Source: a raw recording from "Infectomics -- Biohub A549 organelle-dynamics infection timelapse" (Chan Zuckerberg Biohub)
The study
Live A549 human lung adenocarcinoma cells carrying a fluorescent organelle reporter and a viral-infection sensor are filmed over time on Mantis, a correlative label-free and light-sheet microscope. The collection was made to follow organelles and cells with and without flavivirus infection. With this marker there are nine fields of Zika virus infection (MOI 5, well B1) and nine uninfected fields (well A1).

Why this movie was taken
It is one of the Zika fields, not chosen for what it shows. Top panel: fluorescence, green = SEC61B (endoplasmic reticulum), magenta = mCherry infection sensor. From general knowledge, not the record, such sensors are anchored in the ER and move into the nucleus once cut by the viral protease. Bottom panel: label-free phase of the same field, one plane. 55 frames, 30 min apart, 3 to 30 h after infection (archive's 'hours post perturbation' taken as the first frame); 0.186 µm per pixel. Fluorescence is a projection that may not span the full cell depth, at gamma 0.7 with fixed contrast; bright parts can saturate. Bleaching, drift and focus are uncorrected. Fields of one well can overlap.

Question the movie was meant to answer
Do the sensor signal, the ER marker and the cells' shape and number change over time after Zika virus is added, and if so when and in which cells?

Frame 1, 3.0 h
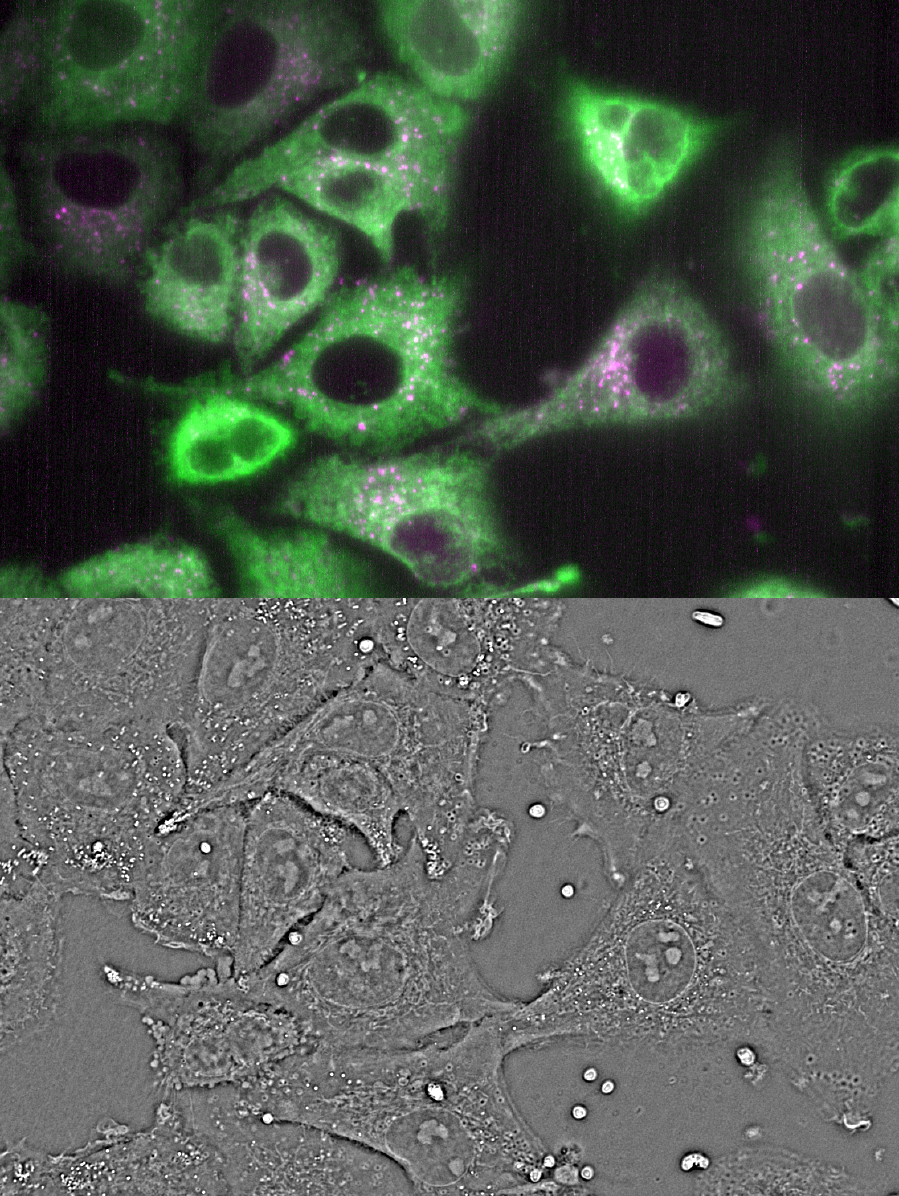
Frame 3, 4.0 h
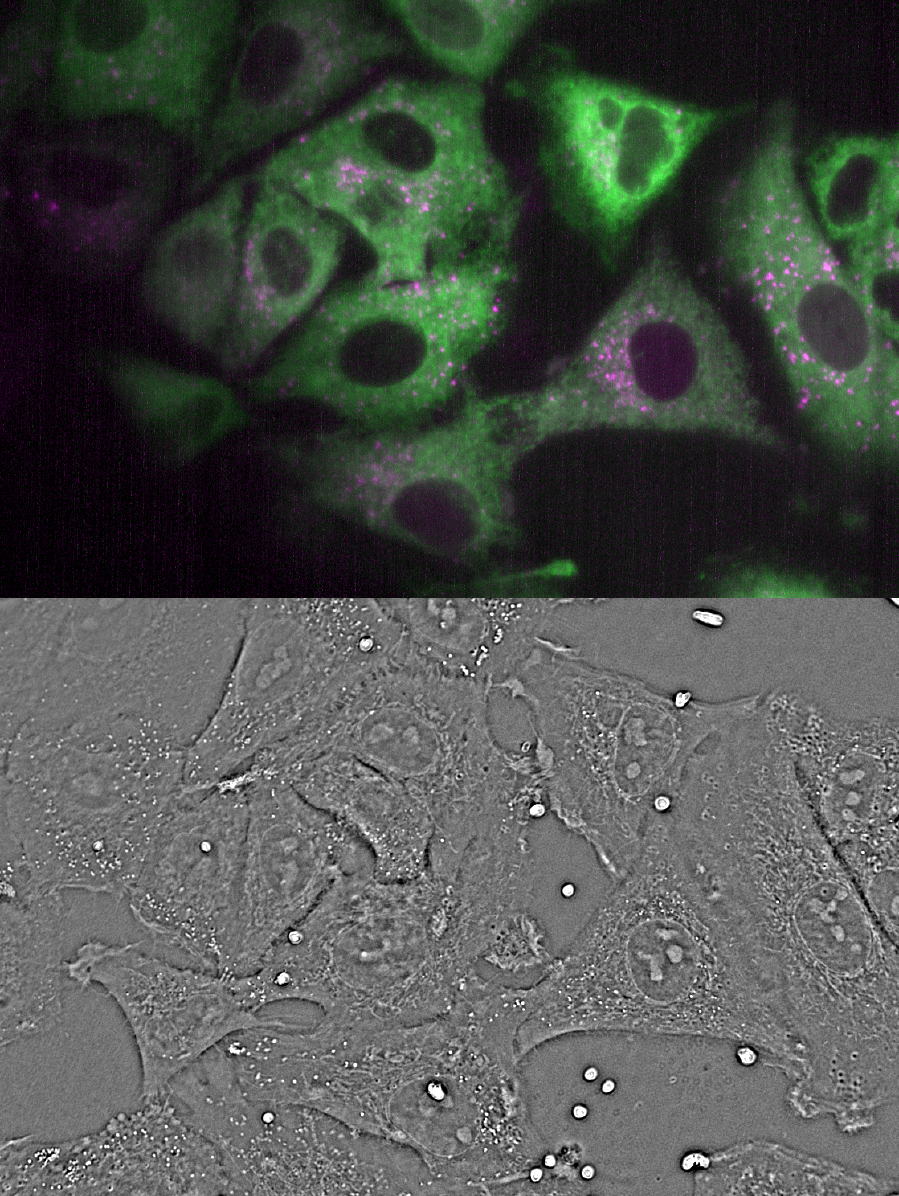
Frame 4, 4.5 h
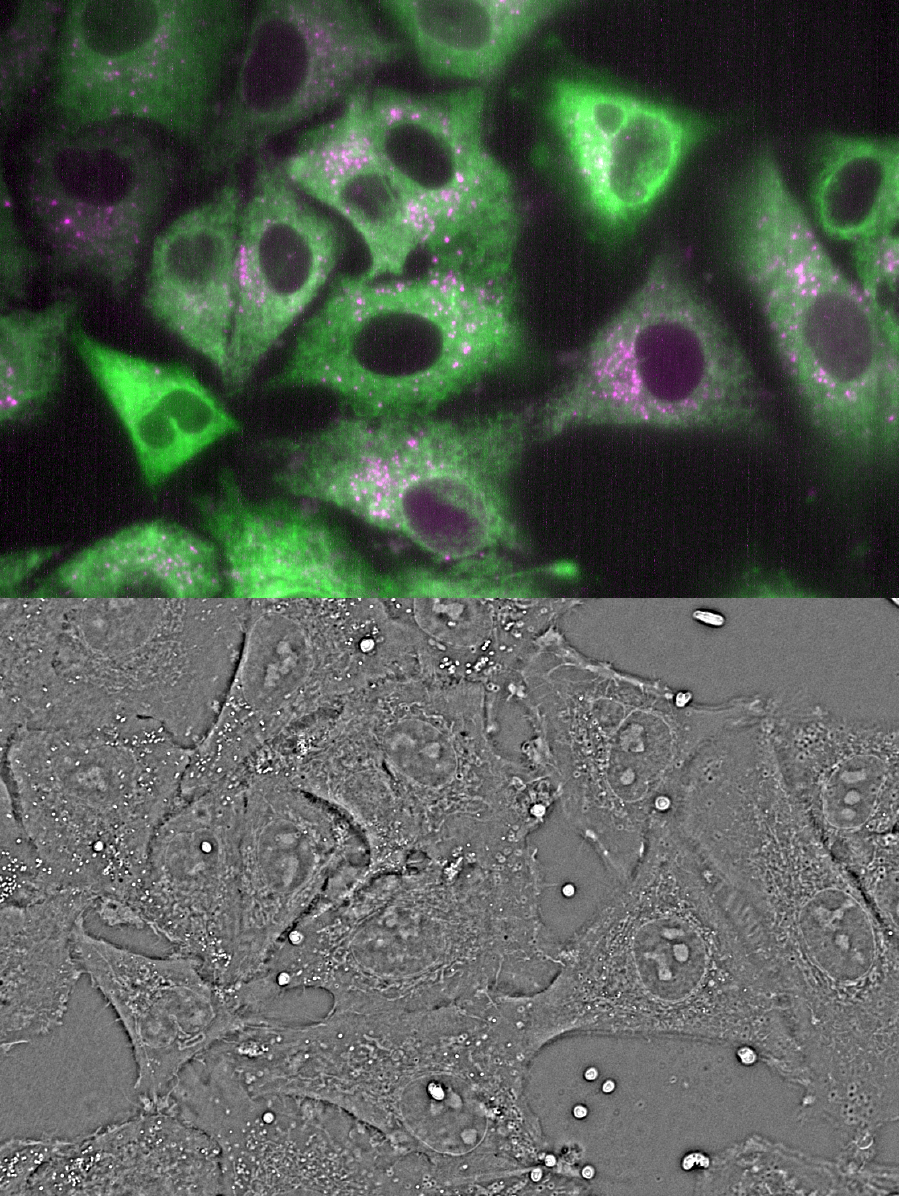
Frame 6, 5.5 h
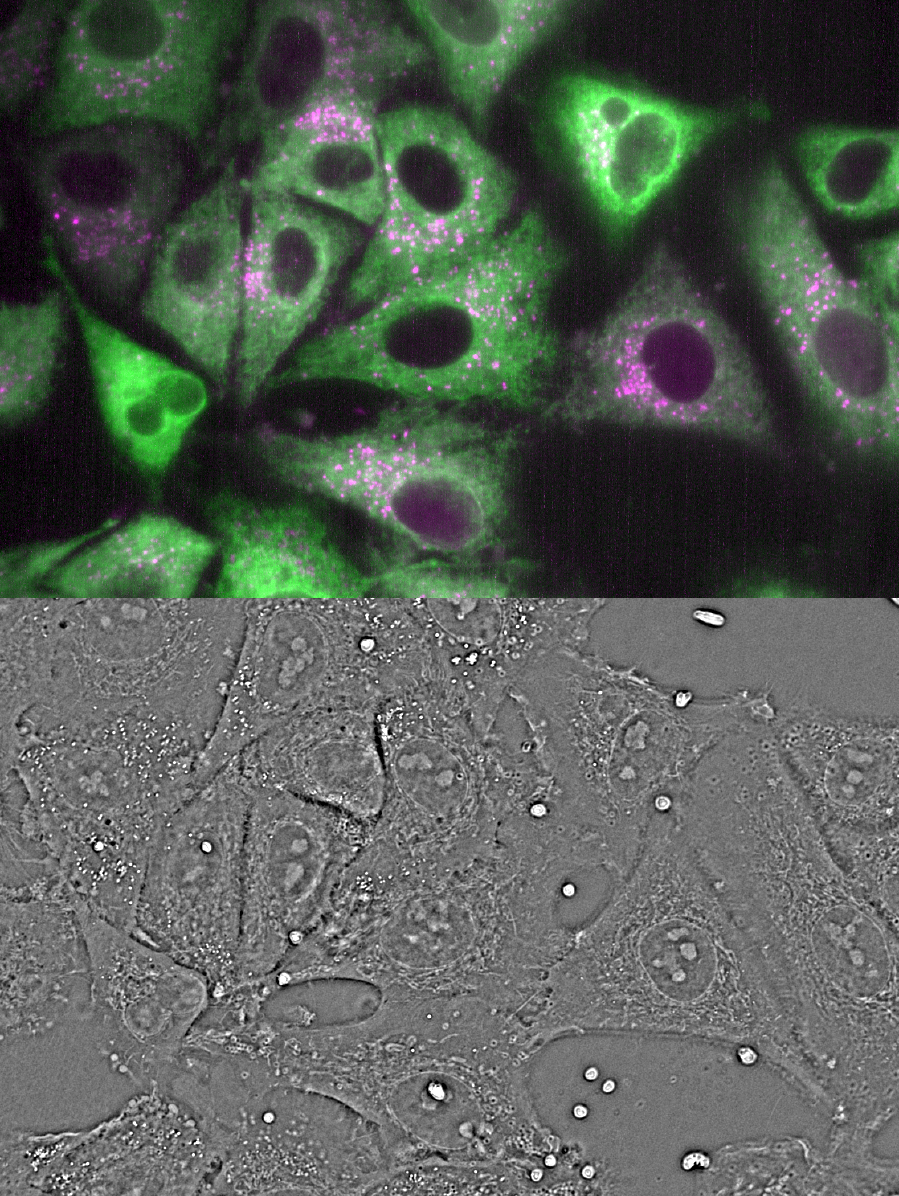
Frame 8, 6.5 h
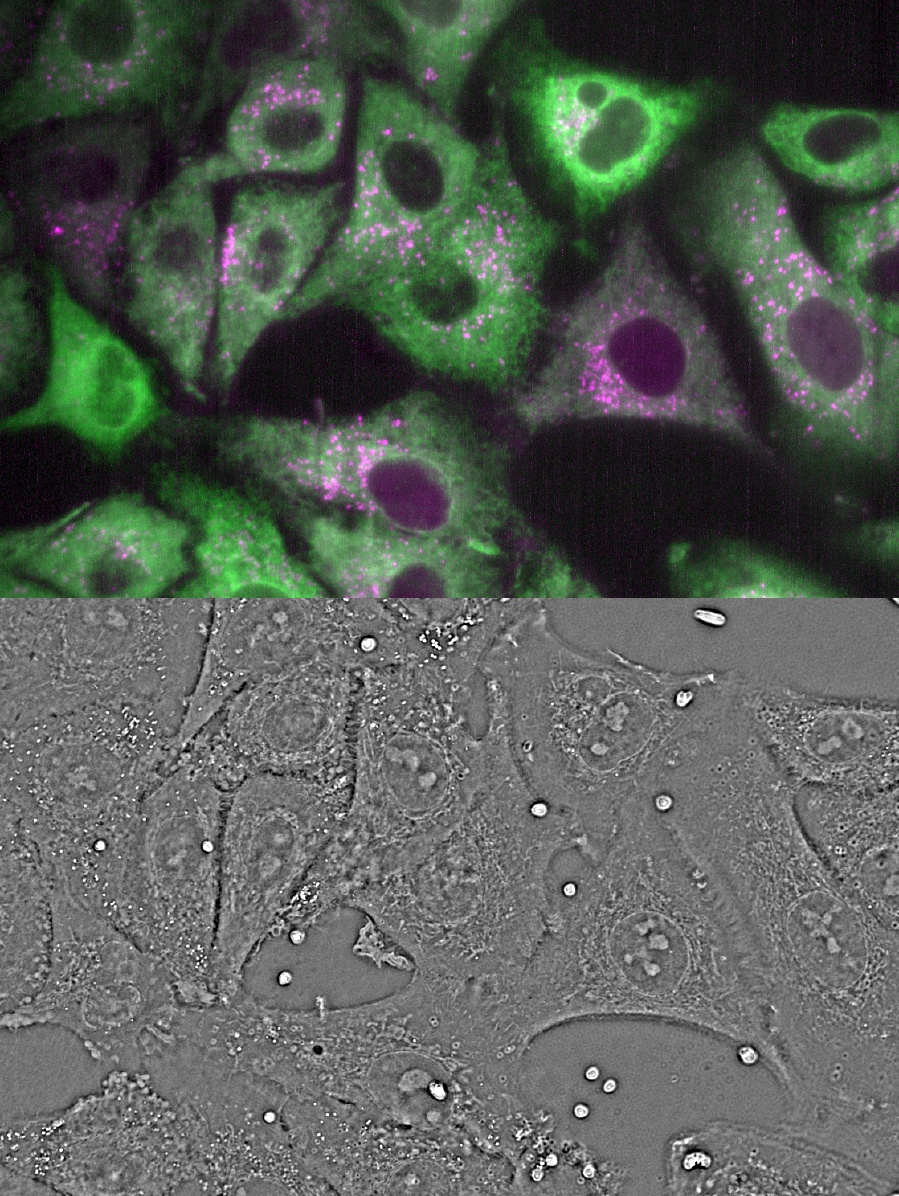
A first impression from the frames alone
Faint nuclear sensor haze at 3 h seems to predict which cells fill strongly later. Seen: nuclei already hazy in the first frames (below centre, right triangular cell) are among the early strong fillers, while the darkest nuclei (central cell and its daughters, puncta-rich neighbour) stay dim to the end. The SEC61B-bright triangular cell also never fills. The left-pair cell, veiled by ER at first, is a partial exception. Inference: later filling may scale with sensor dose or baseline leakage as well as with infection, or early haze may already be cleavage in the most heavily infected cells. Either would change how heterogeneity is read.

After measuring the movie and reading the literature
Early nuclear haze is not specific to infection
Cells whose nuclei look faintly red at 3 hours tend to become redder after Zika virus is added, but uninfected cells carry the same haze without filling, so the haze is mostly a baseline feature and how far it reflects sensor amount is only partly resolved.

What came out against the finding first. In the movie where it was seen, starting haze does not significantly predict later filling (rho 0.31, p=0.32, 12 cells). One of four Zika fields shows no relation. The test meant to separate haze from sensor amount does not do so cleanly: its answer shifts with how the cytoplasm is sampled.

The named cells are described fairly. The below-centre and right triangular nuclei start at 141 and 105 and reach 480 and 310 by frame 30; the central cell's followed daughter and the puncta-rich neighbour start at 24 and 34 and reach 76 and 87. But the dim cells rise several-fold, two or three dark cells fill late, the hazy SEC61B-bright triangle never fills, and the left-pair cell with modest haze ends brightest.

Pooled over four Zika fields the association is moderate (rho 0.47, 38 cells; within-field p=0.006) and survives dropping any field. Without two sensor-null-looking cells it is no longer significant at the last two time points.

The uninfected fields give the firmest result. Nuclei there are at least as hazy (median 133 versus 107) at the same nuclear/cytoplasmic ratio, yet at 14.5 h none of 10 cells has risen by 20 units, against 35 of 37 in Zika. Their slight fall is partly bleaching or focus, since cytoplasm falls too. Haze at 3 h therefore needs no virus and is probably not cleavage. Some infected cells (12 of 34) are already rising by 6.5 h.

What the haze stands for is less sure. Starting cytoplasmic mCherry predicts the rise at least as well (0.57) and haze follows it with or without virus, which fits cells with more sensor having both more baseline and more product. Partial correlations favour cytoplasm with the first ring (0.39 versus 0.14) but are equal with a wider one (0.28 and 0.29), with wide intervals. Cell state could contribute. ER lying over the nucleus adds haze in some cells, not all. Haze does not predict earlier doubling, and its relation to fold rise is negative.

So the reader's baseline alternative is supported, the dose alternative is favoured but not proven, and early cleavage is disfavoured. The nearest paper opened, on a ratiometric ER-to-nucleus protease sensor (PMC11203561), already states that a ratio is needed to remove expression level; Zika reporter A549 clones (PMC5850402) and FlavER (PMC9640912) give the same kinetics. New here is only the per-cell measurement.

Limits: one infected and one control well, hand-placed unblinded seeds, display data with saturation by frame 50, and loss of dying cells. Sensor and virus levels were not measured.

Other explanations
1. Haze is already cleavage in the most infected cells (about 4%). For: pooled correlation. Against: equal haze and ratio without virus; no link to doubling time.
2. ER veil, an optical effect (contributes; sole cause about 6%). For: SEC61B-bright triangle, nuclear green 303, hazy and never fills. Against: below-centre and right triangular cells keep 96 and 87 after green-based correction, and corrected haze vs rise is 0.48, n=38.
3. Cell state (size, cycle, nuclear permeability) drives both, independently of sensor amount (about 25%). For: haze and cytoplasm are not cleanly separable and exceptions are many. Against: nuclear/cytoplasmic ratio unrelated to rise. Not tested directly.
4. Chance: plausible for the main movie alone (p=0.32); under 5% for the pooled result (p=0.006), given one well and unblinded seeds.

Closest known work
Nearest: PMC11203561, PLpro-ERNuc (opened, passages read): a SARS-CoV-2 protease sensor whose two-colour ratio is described as independent of sensor expression level, with out-of-focus light raising resting nuclear signal. Same: the dose and veil principle. Differs: other virus, infection in fixed cells.
PMC5850402 (opened, passages): A549 clones with a Zika NLS-GFP reporter, live; translocation in single cells from 8-9.5 h, none in mock. No test of starting haze seen in the passages.
PMC9640912, FlavER (opened, passages): dengue, U2OS; nuclear signal expressed over the ER marker; rise from about 8 h, none in mock. No test of starting haze seen.
PMC13399571 (opened, passages): mCherry in nuclei of uninfected HeLa and HepG2 cells; a possible source of baseline haze.
PMC12336820 (opened, passages): FlavER substrate location; no haze analysis seen.
Not opened: PMC5697845.
Left as new: only the per-cell measurement, in this dataset, that starting haze is virus-independent and moderately tracks later absolute filling.

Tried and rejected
- Early cleavage as source of haze: contradicted by uninfected haze.
- Nuclear/cytoplasmic ratio, doubling time and upward fold rise as outcomes: no support.
- ER veil as whole cause: correction leaves haze in key cells.
- Clean separation of haze from sensor amount: failed; depends on ring.
- First overlap test failed its control; replaced by a high-pass test that passed its control.
- Could projection, averaging or excerpting make it? The projection adds ER veil and may miss depth; no nuclear disc saturates at f1 or f30, but at least one does at f50 (up to 91% of pixels), so late ranks are compressed; black-point clipping reaches 56% of pixels in the darkest disc at f30. Averaging daughters and loss of dying cells bias late values. None explains the equal haze in uninfected cells.
- Not run: raw unclipped stacks, blind seeding, independent sensor or viral antigen level (not available here), and the remaining fields (the five-movie limit was used).

